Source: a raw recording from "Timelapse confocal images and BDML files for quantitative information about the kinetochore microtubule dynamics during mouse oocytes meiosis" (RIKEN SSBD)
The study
The authors film live mouse oocytes in meiosis I (the archive's tag says mitotic cell cycle) to study how Aurora B/C kinase and PP2A-B56 phosphatase regulate kinetochore-microtubule attachment.

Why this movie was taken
It belongs to a series following PP2A-B56epsilon in control medium or monastrol, an inhibitor of the spindle motor Eg5 (kinesin-5). This oocyte is in monastrol; dose and time of addition are unknown. It expresses 3mEGFP-PP2A-B56epsilon, a regulatory subunit of PP2A, and H2B-mCherry, which marks chromosomes. Left panel: H2B red, PP2A-B56epsilon green; middle: PP2A-B56epsilon alone, grey; right: transmitted light. Channels were identified by appearance. All panels show one 30 µm field, not the whole oocyte; 0.079 µm per pixel is given. There are 44 frames about 15 min apart according to the archive, spanning 10 h 48 min; no clock is printed. Images are z-projections, so depth is lost. The field is probably re-centred during imaging, so whole-field shifts are not chromosome movement. Contrast is fixed, with smoothing and no bleaching correction; green is weak and stretched, so its fine grain is noise. Microtubules are not labelled.

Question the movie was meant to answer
Where is PP2A-B56epsilon relative to the chromosomes over time with Eg5 inhibited, and how are the chromosomes arranged?

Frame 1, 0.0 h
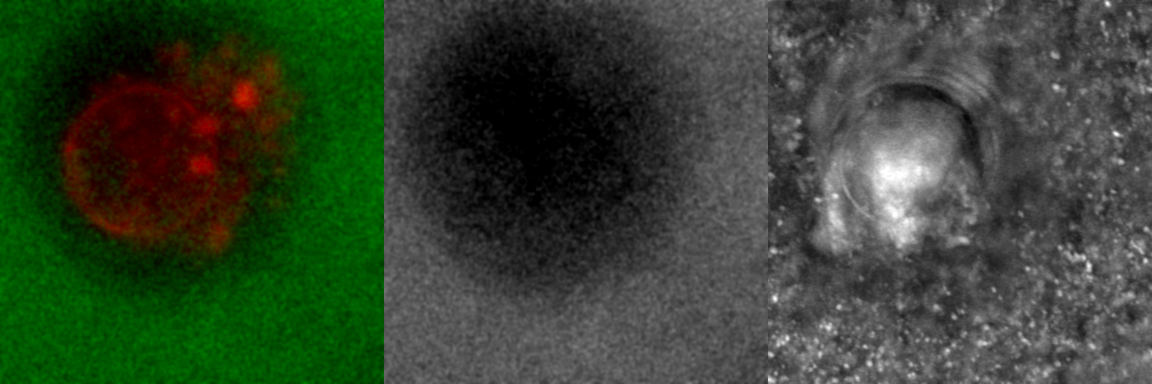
The oocyte is still in prophase I arrest, or only just leaving it, with its nucleus (germinal vesicle) apparently intact. PP2A-B56epsilon fills the cytoplasm but is largely kept out of a rounded region about 20 µm across, as expected if the envelope still blocks entry; the soft edge fits a sphere seen in projection. H2B-mCherry marks chromatin wrapped around a smooth body about 12 µm wide, the nucleolus, which stands out against granular cytoplasm in transmitted light. Denser clumps beside it are probably chromocentres, where pericentromeric heterochromatin clusters. This resembles the surrounded-nucleolus state of fully grown, meiotically competent oocytes.

Normally, Cdk1 activation breaks down the envelope, the chromatin condenses into 20 bivalents, and many acentriolar microtubule-organizing centres build a spindle that Eg5 pushes into a bipolar shape by sliding antiparallel microtubules apart. Aurora B/C destabilizes incorrect kinetochore attachments; PP2A-B56 opposes it and helps stabilize attachments. BubR1 brings PP2A-B56 to kinetochores and Sgo2 brings it to centromeres [PMC7072534]; in human cells the epsilon isoform sits mainly at the Sgo2-marked centromere [PMC6398977]. In other monastrol-treated mouse oocytes, the organizing centres merge into one at the middle of a monoaster [PMC4501430]. The movie asks where B56epsilon then goes and how the bivalents arrange. No individual bivalents or phosphatase foci on the chromatin are resolved yet, so this frame is the pre-spindle baseline.

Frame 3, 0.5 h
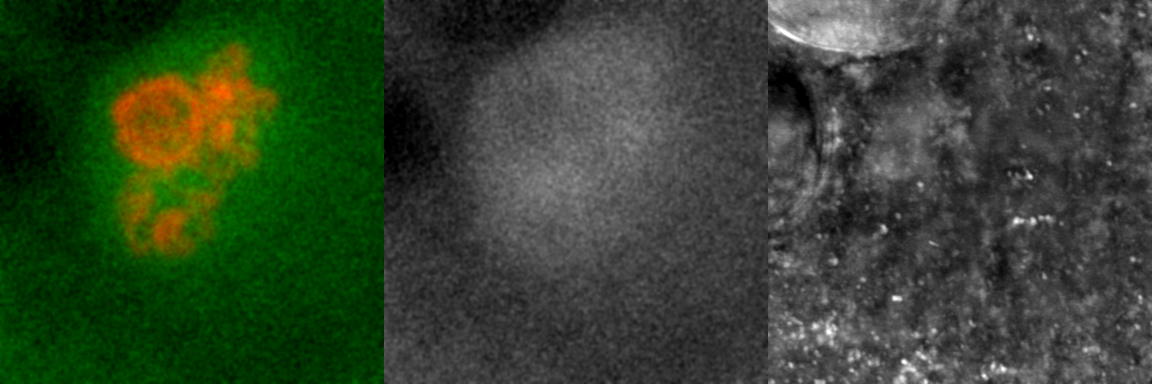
The oocyte has resumed meiosis: its germinal vesicle breaks down abruptly between 0.3 and 0.5 h. At 0.3 h PP2A-B56epsilon was still strongly excluded from the nucleus, but now it floods the chromosome region, so the envelope no longer keeps it out, as expected once Cdk1 is active. B56epsilon is now brighter there than in surrounding cytoplasm, across a zone about as wide as the former nucleus. Probably the freed nuclear space still holds few organelles and so more soluble protein per volume; binding to early microtubules or membranes is possible but untested. No kinetochore-like foci stand out.

The nucleolus is dismantling: its smooth, refractile body has gone, and the H2B ring around it has shrunk from about 12 to 7 µm. H2B has brightened into thick, looping strands on and beside this ring, indicating condensation, though bivalents remain unresolved. The smooth spheres excluding B56epsilon nearby are probably injected oil droplets. Eg5 inhibition has no readable effect yet.

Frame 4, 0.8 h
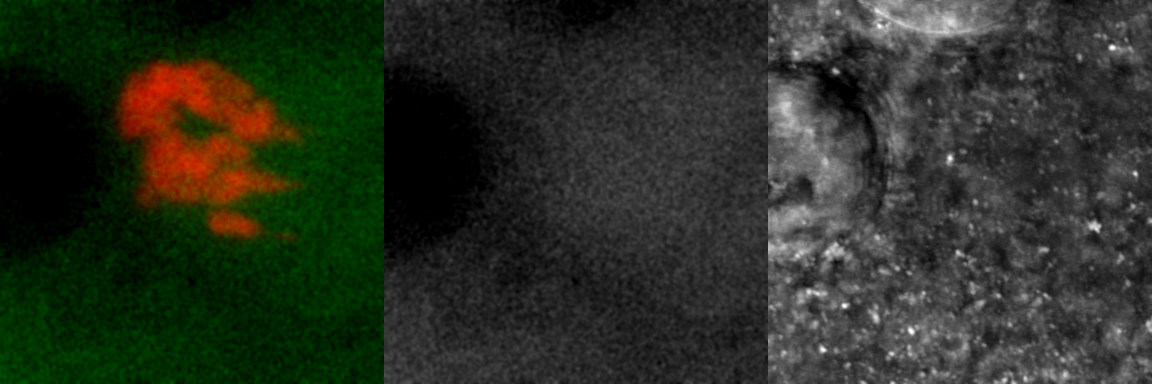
The chromatin is condensing and drawing together as the nucleolar remnant finishes dispersing. The 7 µm H2B ring is lost, leaving an irregular gap of a few micrometres in a thick, brighter chromatin mass. Its overall length falls from about 17 to 14 µm, and one small clump lies apart. Condensin activity probably drives the compaction, while cytoskeletal forces may help gather the chromatin; individual bivalents remain unresolved.

Several chromatin projections taper in the same direction, away from the neighbouring droplet. Early microtubule pulling could do this, but so could movement while the z-stack was collected, so they do not show where a pole lies.

PP2A-B56epsilon has lost most of its enrichment around the chromosomes. The faint zone that remains is broad and off to one side, and does not trace the chromatin, which supports a soluble pool mixing with cytoplasm. Its signal also falls in the surrounding cytoplasm, so bleaching or changed depth may contribute. Without foci, kinetochore recruitment is not yet detectable, and monastrol's effect remains unreadable.

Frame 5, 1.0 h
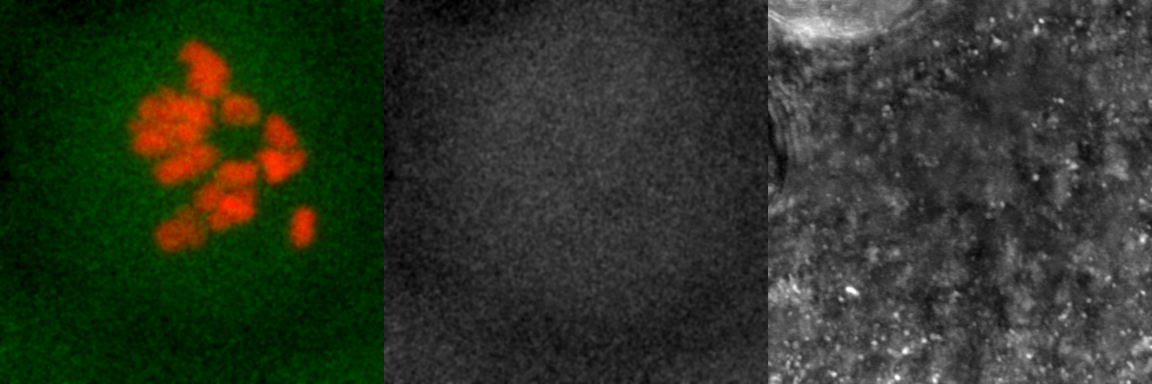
The chromatin has resolved into separate condensed bodies, so bivalents are now individualizing. The thick continuous mass has broken into roughly ten compact clumps, several about 2-3 µm across. With 20 bivalents expected, many must still overlap in projection, especially in the largest cluster. Condensin compaction and release of chromosome-chromosome contacts probably drive this, perhaps with early microtubule forces.

The set spreads slightly, from about 14 to 16 µm, with several bodies loosely surrounding a gap of 3-4 µm and one lying apart. A ball of microtubules could occupy that gap, but it could equally be inherited from the nucleolar remnant. It is too early to call this a monopolar arrangement. The tapered projections are gone, so they were transient or a product of movement during imaging.

PP2A-B56epsilon forms a faint, broad haze now roughly centred on the chromosomes, coinciding with less granular cytoplasm. That fits a soluble pool in an organelle-poor zone; no kinetochore-like foci are visible.

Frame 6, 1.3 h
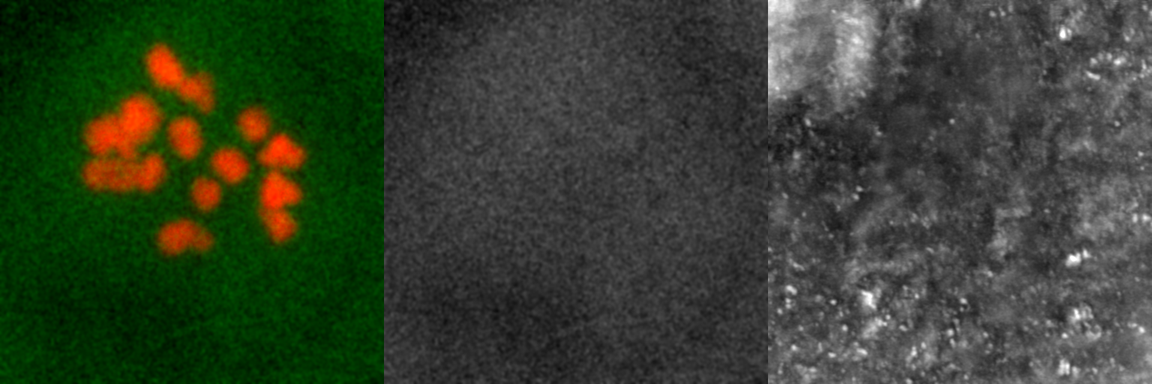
The bivalents are separating and spreading apart. The largest cluster has broken up, and about a dozen H2B bodies can now be told apart, several of them isolated, compact and 2-3 µm across, a size that fits single bivalents. The rest of the expected 20 probably overlap in the remaining clumps. The set widens along one axis from about 14 to 17 µm while its other dimension holds near 16 µm, so the bodies move apart rather than merely shrinking. Growing microtubules and chromokinesins could push them outward. Such movement need not require Eg5, but without labelled microtubules this is a guess.

The central gap has not persisted: bodies now lie across the middle. That weakens the case for a simple ring, though a shell around a microtubule ball would also look filled in projection. Neither a plate nor a monopolar rosette is evident.

PP2A-B56epsilon remains a weak, diffuse haze with no foci on the now separate bodies, so any kinetochore pool is still below detection.

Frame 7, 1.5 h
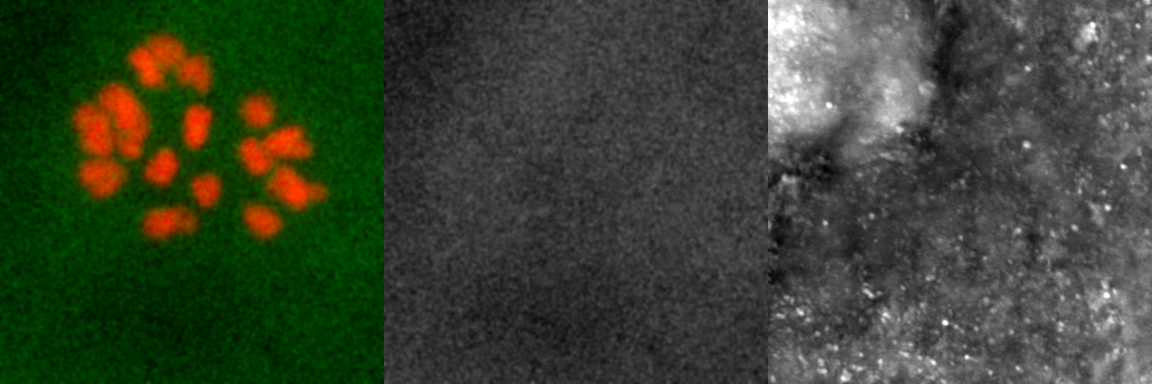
The bivalents keep spreading outward and individualizing. About 15 H2B bodies can now be told apart, up from about a dozen, as the clumps at the edge of the set loosen. The set widens along the same axis as before, from about 17 to 20 µm, while the other stays near 16 µm. The bodies remain compact, so they are being moved apart rather than decondensing. Continued outward push from growing microtubules and chromokinesins, neither seen here, could explain this without Eg5.

Most bodies now lie toward the periphery, with about three inside and a clear lane of a few micrometres opening between the main groups. This is a looser, partly hollow arrangement, not yet a monopolar rosette or a plate. Some bodies look elongated, one with a short tail; this could be tension on a bivalent, overlap or tilt.

PP2A-B56epsilon stays diffuse and does not mark the bodies, so stable kinetochore recruitment is still undetected.

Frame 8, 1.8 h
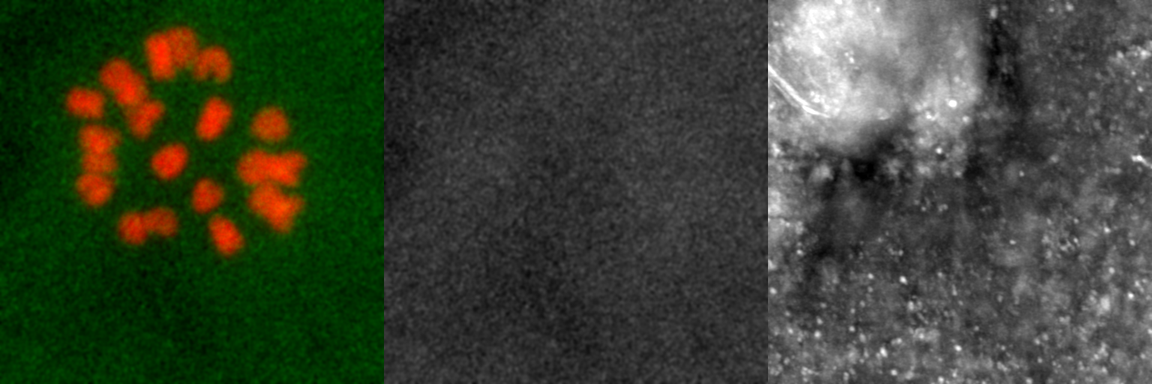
The bivalents are rearranging into a rounder, more evenly spaced set. The clump on one side has broken up, and about 18 H2B bodies can now be told apart, close to the expected 20. The set's long dimension slips from about 20 to 19 µm while the other grows from 16 to 18 µm, so the earlier one-axis widening has given way to a near-circular outline. Not all bodies separate: those on the opposite side sit closer together.

Most form a rough ring, with about four inside. In other work, bivalents move onto the surface of a microtubule ball early in prometaphase; a shell seen in projection would explain both the ring and its inner bodies. A flat ring seen end-on remains possible. No common inward point is evident, so a monopolar rosette is not established.

One peripheral body is arch-shaped, probably a bivalent bent at a chiasma. PP2A-B56epsilon remains diffuse, with no foci on these well-separated bodies, so kinetochore recruitment is still undetected.

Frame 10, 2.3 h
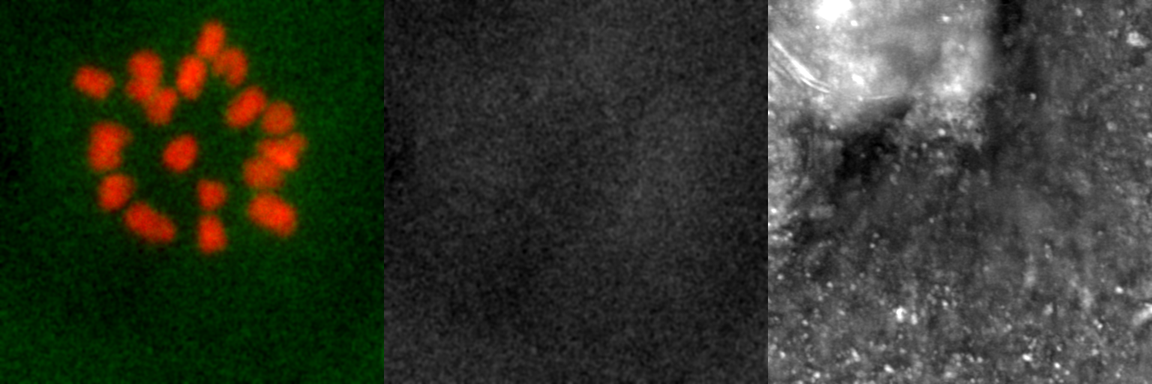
The bivalents have finished most of their outward sorting and now hold a hollow, roughly circular set. Two bodies that lay well inside moved out next to the periphery, mostly by 2.0 h, leaving one near the middle and another partway out; neighbours otherwise largely keep their places. The outline stays about 18 µm across, so the bivalents redistribute within the set rather than widening it. Chromosomes held on the surface of a microtubule ball, or round a single pole, would both fit.

Several elongated bodies now point roughly toward the middle, as pulling from a central pole might produce, but others lie along the ring. This hints at a monopolar arrangement without establishing it. A two-lobed body on the ring has become one smoother, elongated body, so rotation or overlap makes exact counts uncertain.

PP2A-B56epsilon remains diffuse with no foci, so kinetochore enrichment is still undetected despite well-separated bivalents.

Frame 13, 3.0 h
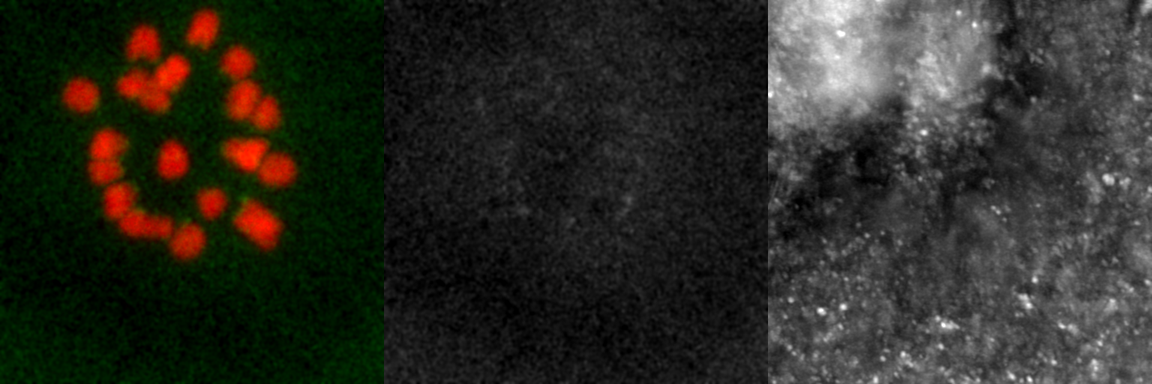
The bivalents have settled into a hollow, ring-like set, and PP2A-B56epsilon gives its first hint of recruitment to them. Faint specks rise above the haze, mostly at the central-facing edges of several peripheral bivalents. The clearest sits on the large bivalent near the end of the ring, where a trace was already visible at 2.8 h. Most other specks are close to noise, and falling cytoplasmic signal may help reveal them. If these are kinetochores or the centromeres beneath them, recruitment by BubR1, Sgo2 or both has probably begun, and their inward position would favour attachment toward a shared central pole, as expected with Eg5 inhibited.

The bivalents otherwise mostly keep their neighbours. The set lengthens slightly in one direction, from about 18 to nearly 20 µm, without forming a plate, and one bivalent stays near the middle. Several bodies now look rounder, so the earlier hint from inward-pointing shapes has not strengthened. A microtubule ball with bivalents on its surface remains possible.

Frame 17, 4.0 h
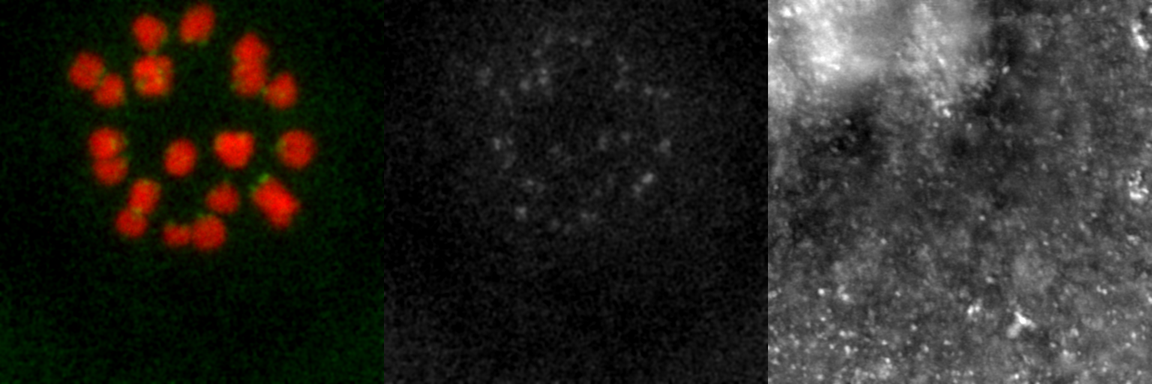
PP2A-B56epsilon is now clearly recruited to the bivalents. The faint specks of 3.0 h have become roughly 20 discrete foci distributed around the set, building gradually and clearest by 4.0 h. They brighten while the cytoplasmic haze dims, so bleaching alone cannot explain them. Their small size and position at chromosome edges fit kinetochores or adjacent centromeres. BubR1 could load them at the kinetochore; Sgo2 could load them at the centromere, where this isoform mainly sits in human cells [PMC6398977]. The movie cannot tell these apart.

Most foci on peripheral bivalents face the middle of the set. The large bivalent carries two close together on its inward edge, perhaps the kinetochores of both homologues turned the same way. This strengthens the case for a shared central pole, as expected with Eg5 inhibited, though without labelled microtubules attachment is inferred.

The bivalents loosen into a rounder set about 19 µm across: an inner cluster breaks up as one member moves outward, and a touching pair separates. One bivalent remains near the middle, perhaps above or below the presumed pole in projection. No plate forms.

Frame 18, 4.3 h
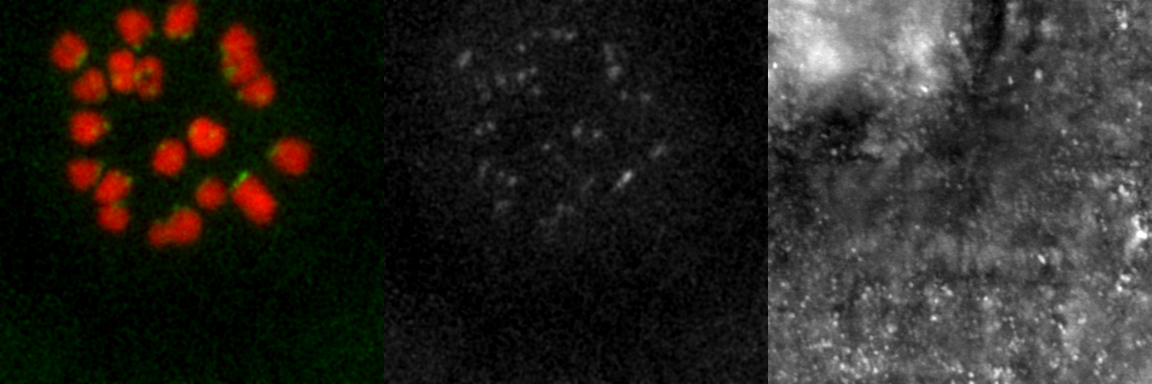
The bivalents keep accumulating PP2A-B56epsilon on their inward sides while they spread a little further apart. Many foci are brighter than at 4.0 h, including those on the ring's edge, against a haze that stays low, so the kinetochore-proximal pool is still growing. The large bivalent shows this best: its two foci now form a bright bar nearly 2 µm long across its inner end, with its long axis pointing toward the middle. That fits both homologues' kinetochores lying side by side toward one pole, an orientation expected without Eg5, though microtubules remain unseen.

An overlapping pair resolves into an elongated body and an open loop. Mouse chromosomes are telocentric, with the centromere at one end, so the loop is probably a bivalent whose homologues bow apart between two crossovers, or between a crossover and their centromeres. With a touching pair on the edge also separating, about 20 bodies can be counted, as expected. The set widens from about 19 to 20-21 µm, but one interior bivalent moves closer to the central one. Not every focus faces inward, the loop's included, so single-pole attachment is probably not uniform.

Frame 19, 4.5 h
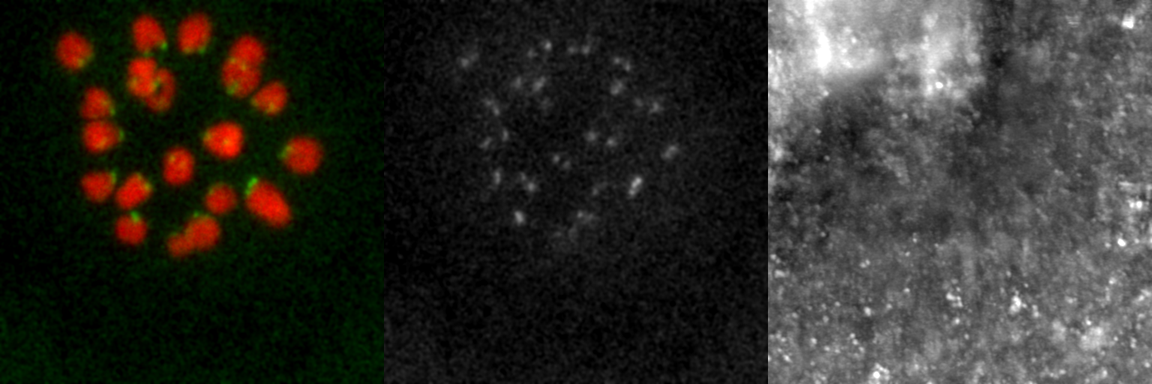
The bivalents keep their PP2A-B56epsilon-marked sides toward the middle, about as consistently as at 4.3 h, while the set holds at about 20-21 µm across. One peripheral bivalent pulls away from its neighbour, and its faint smear of B56epsilon becomes a compact, bright inward focus. Several bivalents, including two at the ring's edge, now show two foci along their inward side, as only the large bivalent did clearly before. Its own bar persists but tilts slightly, so the bivalent keeps its orientation. Paired foci on one side are probably the kinetochores of both homologues facing a shared pole, the syntelic arrangement expected when Eg5 cannot separate poles. The brighter, sharper foci may reflect more B56epsilon loading, less overlap, or a slightly brighter image at this time.

The bivalents remain mobile: two on the ring close up until they touch, while the two near the middle separate from about 3.3 to 4.2 µm, so their earlier approach was not lasting. One of these tapers toward a focus, possibly under pulling force. The loop's focus still does not face the middle.

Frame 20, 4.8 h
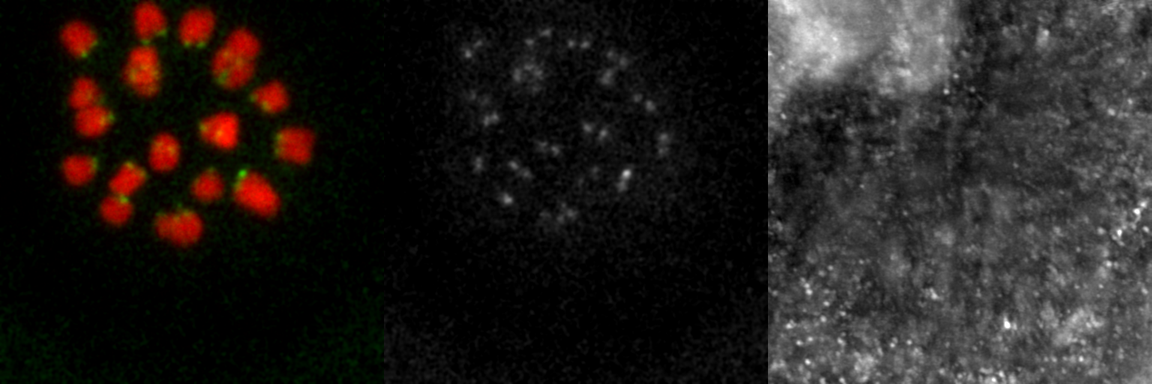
The bivalents keep their single-pole-like arrangement and adjust locally instead of building a plate. Paired PP2A-B56epsilon foci now stand out more clearly on the inward sides of two outer bivalents, adding to the evidence that both homologues' kinetochores face a shared pole. The interior bivalent that was already tapering becomes distinctly wedge-shaped with a focus at its tip, which fits sustained pulling on a kinetochore, although tilt could contribute. The bivalent near the middle carries foci over its body, as might be seen if its pole lay above or below it.

The loop bivalent slides into overlap with its neighbour, so its kinetochores can no longer be assigned. Two bivalents on the opposite side come into contact, while the set stays about 19-20 µm across. The large bivalent's B56epsilon bar becomes one bright focus with a faint tail; rotation or unequal loading could explain this. The cytoplasmic haze halves in this one step, but it does so in the control oocyte too, so the drop is probably in the imaging. The foci hold their contrast despite it, so the bound pool is at least maintained and may still be growing.

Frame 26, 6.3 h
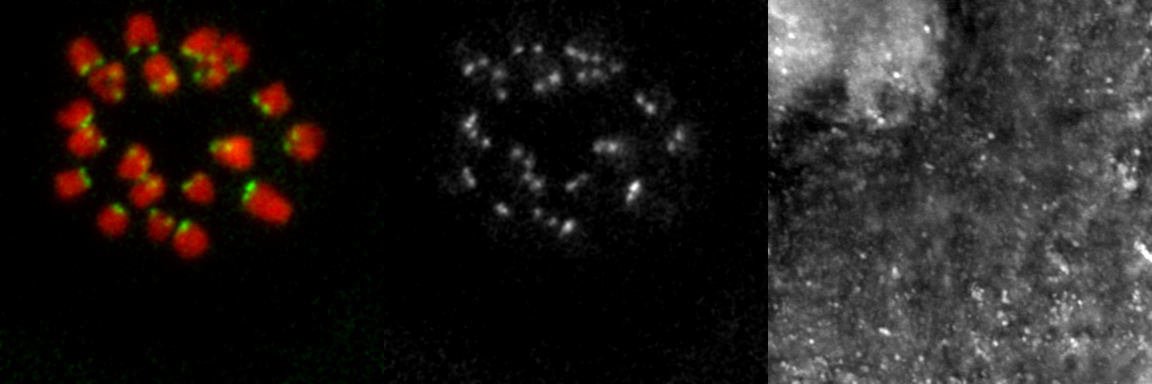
The bivalents load more PP2A-B56epsilon near their kinetochores and settle into a clearer single-pole-like ring. The contrast of the foci rises by about two-thirds between 4.8 and 6.3 h while the haze falls, so the bound pool is growing. No plate forms, so this loading does not seem to require bi-orientation. It probably tracks time in meiosis: in other mouse oocytes, BubR1 phosphorylation and PP2A-B56 build up independently of tension, proposed to follow rising Cdk1 and Plk1 activity [PMC7072534]. The rise should favour stabilizing whatever attachments exist.

The bivalent near the middle shifts about 2 µm within the set to lie among its neighbours, with some back-and-forth until about 5.8 h, leaving a clear core about 6 µm across. A central microtubule aster pushing on the arms could do this. The set stays about 20 µm across.

The large bivalent regains its inward bar, and the wedge-shaped one keeps its tip focus inward. The loop separates from its neighbour by 5.3 h and later shows two foci on its inward side, so its earlier orientation was probably corrected, strengthening the syntelic reading.

